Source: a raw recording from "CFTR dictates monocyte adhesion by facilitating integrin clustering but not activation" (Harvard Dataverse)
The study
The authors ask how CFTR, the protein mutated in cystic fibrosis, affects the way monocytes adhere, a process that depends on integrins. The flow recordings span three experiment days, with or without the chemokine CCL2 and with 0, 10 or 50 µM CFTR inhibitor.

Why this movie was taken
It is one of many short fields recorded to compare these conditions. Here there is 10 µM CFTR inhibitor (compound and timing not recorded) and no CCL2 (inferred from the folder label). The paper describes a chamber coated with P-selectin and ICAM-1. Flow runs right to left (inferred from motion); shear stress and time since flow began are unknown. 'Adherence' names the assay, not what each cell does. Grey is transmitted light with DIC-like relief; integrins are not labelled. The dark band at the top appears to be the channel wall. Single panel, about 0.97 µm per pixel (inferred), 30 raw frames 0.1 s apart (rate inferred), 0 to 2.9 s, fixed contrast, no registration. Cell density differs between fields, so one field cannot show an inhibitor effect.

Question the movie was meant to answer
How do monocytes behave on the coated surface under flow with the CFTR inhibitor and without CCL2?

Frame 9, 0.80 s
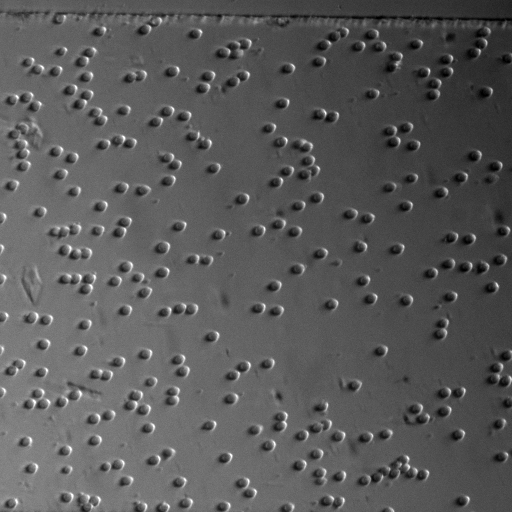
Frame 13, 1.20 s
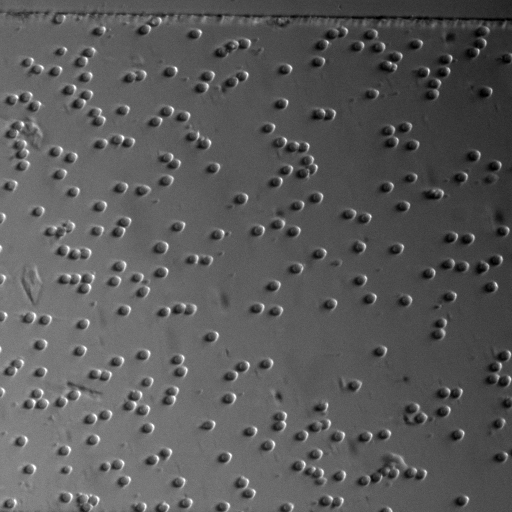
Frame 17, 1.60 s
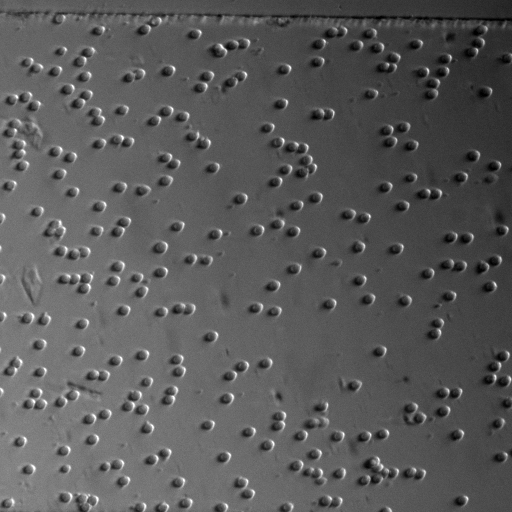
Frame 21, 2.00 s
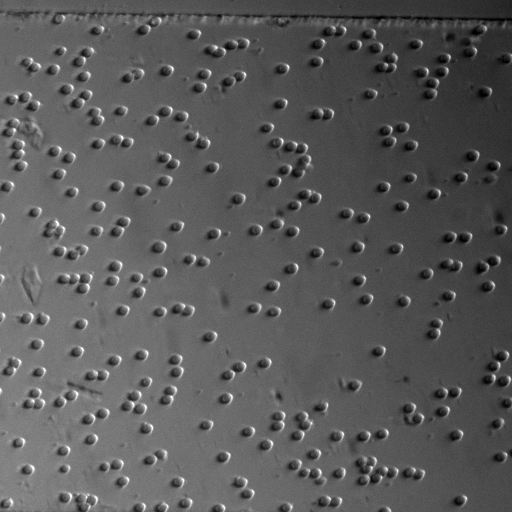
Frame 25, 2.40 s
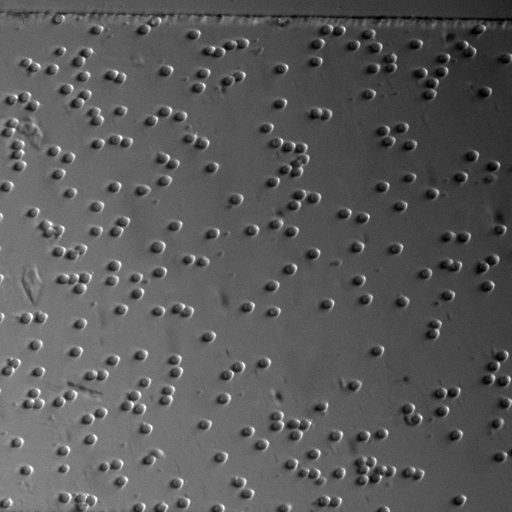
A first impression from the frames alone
Released monocytes travel faster than passing near-floor cells, yet some are held again before they could sink back. Released cells move at about 300 to 550 µm/s, while near-floor drifters move at about 200 µm/s. This suggests the released cells left from roughly a second-layer height, perhaps from on top of neighbours. A leukocyte sinks only a few µm/s by a Stokes estimate, so it would drop about 1 µm in the 0.1-0.3 s before it is held again. Gravity therefore cannot explain the quick recapture. Running into a protruding bound cell can, and both recaptures end beside a bound cell or small group. Bound monocytes may act as catching posts for cells too high to touch the P-selectin coating. The identity of the 1.70-1.90 s traveller is very probable, not certain.

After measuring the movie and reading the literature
Detached monocytes caught again beside bound neighbours
Two monocytes that broke loose in flow stopped again within about a fifth of a second beside a bound cell, but lone cells released from bare floor in two other fields moved at least as fast, so speed alone does not show that they were travelling high above the surface.

Height, bond partner and shear could not be measured here, so no mechanism of capture is tested directly. What can be tested is whether speed and position require the reader's explanation. They do not.

A monocyte held on a selectin coating under flow lives between rolling and loss. The reader proposed that released cells leave from on top of neighbours, travel too high to touch the coating, and are stopped because bound cells stick up like posts.

The events exist. I followed five releases; of four with a known fate, three were held again, two beside bound cells. In the lower cluster an extra overlapping cell is gone in frame 9 and its streaks end on a bound pair by frames 11-12. A second cell arrives in flow, meets a bound cell in frame 12, leaves in frame 18, crosses about 65 px in the next frame and is held 11 px from another bound cell. The third re-held cell jumped about 20 px and stopped on bare coating, 32 px from any neighbour, one of the outcomes named as refuting.

Speed does not establish height. Two lone floor cells, one in each of two other fields, left at 844 and 1164 µm/s with nothing beneath them, against about 440-650 for the two recaptured cells. Measurements that cut the other way: another lone cell gave about 407 µm/s (a lower bound), and automated lone releases in the dense long field about 370. Crowding and local flow may differ, so the comparison removes the argument for height without proving the cells stayed low. Of five passers in the main movie, two were slow, as the reader said, and three were at about 400 to 1500 µm/s.

Stopping beside a neighbour says little in a crowd: 39-52% of the floor is within contact range. Two of two recaptures is not beyond chance (p = 0.15-0.27); automated stops were 3 of 6 and 40 of 48, near expectation. A hand list (5 of 6) and one brief hold in a sparse field lean towards contact, so a modest preference remains possible.

Raw frames were used, but exposure blur, projection onto one plane and 3 s excerpts hide height, could make neighbours at different heights look touching, and cut off fates. They would not create the streaks.

Secondary capture of monocytes by bound leukocytes is established (PMC6527602). The record does not discuss these events; the paper was unavailable. Side-view, faster imaging with L-selectin and PSGL-1 blocked separately would settle the mechanism.

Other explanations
A. Geometric catching of cells too high to reach the coating (first reader): about 15%. For: event 1 started from an overlapping, apparently upper cell; 2 of 2 recaptures end beside bound cells; hand list 5 of 6; sinking by a Stokes estimate is only 2.6-5.3 µm/s, so gravity could not bring a high cell down in time. Against: speed does not show height; automated contact rates match chance. Height untested.

B. Molecular secondary capture by bound leukocytes (L-selectin/PSGL-1), a form of the best explanation: about 40% for at least one recapture. Known for human monocytes on P-selectin. Untested here: images cannot separate it from trapping or from floor bonds in a neighbour's slow wake.

C. Broken and re-formed bonds or tethers on the coating, another form of the best explanation: shown possible by 1 bare-floor jump and stop. No tether is visible. Unlikely as one intact tether for event 2, which crossed about 110 px.

D. Mistaken identity: under 5% for event 2, about 10% for event 1.

E. Imaging artefact: under 2% for the motion itself. A side-by-side contact could be two cells at different heights in projection; that is not excluded.

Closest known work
Nearest: PMC6527602 (L-selectin review, opened at passages). It says L-selectin/PSGL-1 binding in trans supports adhesion of monocytes by secondary tethering to already adherent leukocytes, and cites Lim et al. 1998 (J Immunol 161:2501-8) on PSGL-1-mediated secondary capture of human monocytes on P-selectin under flow. Same: monocytes, P-selectin, bound cells as catchers. Differs: molecular rather than height-based, and not about cells just released. Lim 1998 itself was not opened. Left as possibly new: only that 2 just-released cells were stopped this way, which these data do not show to be beyond chance.

PMC3281875 (side-view micro-PIV, opened at passages): moving tumour cells tend to be captured on the downstream side of an adherent neutrophil; touching lowers drag. Differs: tumour cell-neutrophil pairs.

PMC8230032 (tether review, opened at passages): tether breakage gives a sudden jump of about 2 µm in rolling neutrophils; its reference list includes Kunkel 1998 on primary and secondary capture. Differs: jumps here are about 20 µm or more.

From memory only, not opened: neutrophil string formation and cell-collision studies.

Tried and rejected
Phase correlation as a stage-drift test: it followed rolling cells, so debris was used. Automated track starts and ends in field 7 (465 and 489) were mostly detection flicker and not used alone. Automated streak-linked captures in NA field 3 (2 of 2 in contact, null 0.0) favour contact, but were set aside because they belong to groups of cells shifting together. The automated set in main (6 stops) missed or misplaced some hand-listed events, so its agreement with chance is weak evidence. The visual montage of field 7 was too crowded to score contact against bare floor. Focus was not used to estimate height. No inhibitor effect was tested.

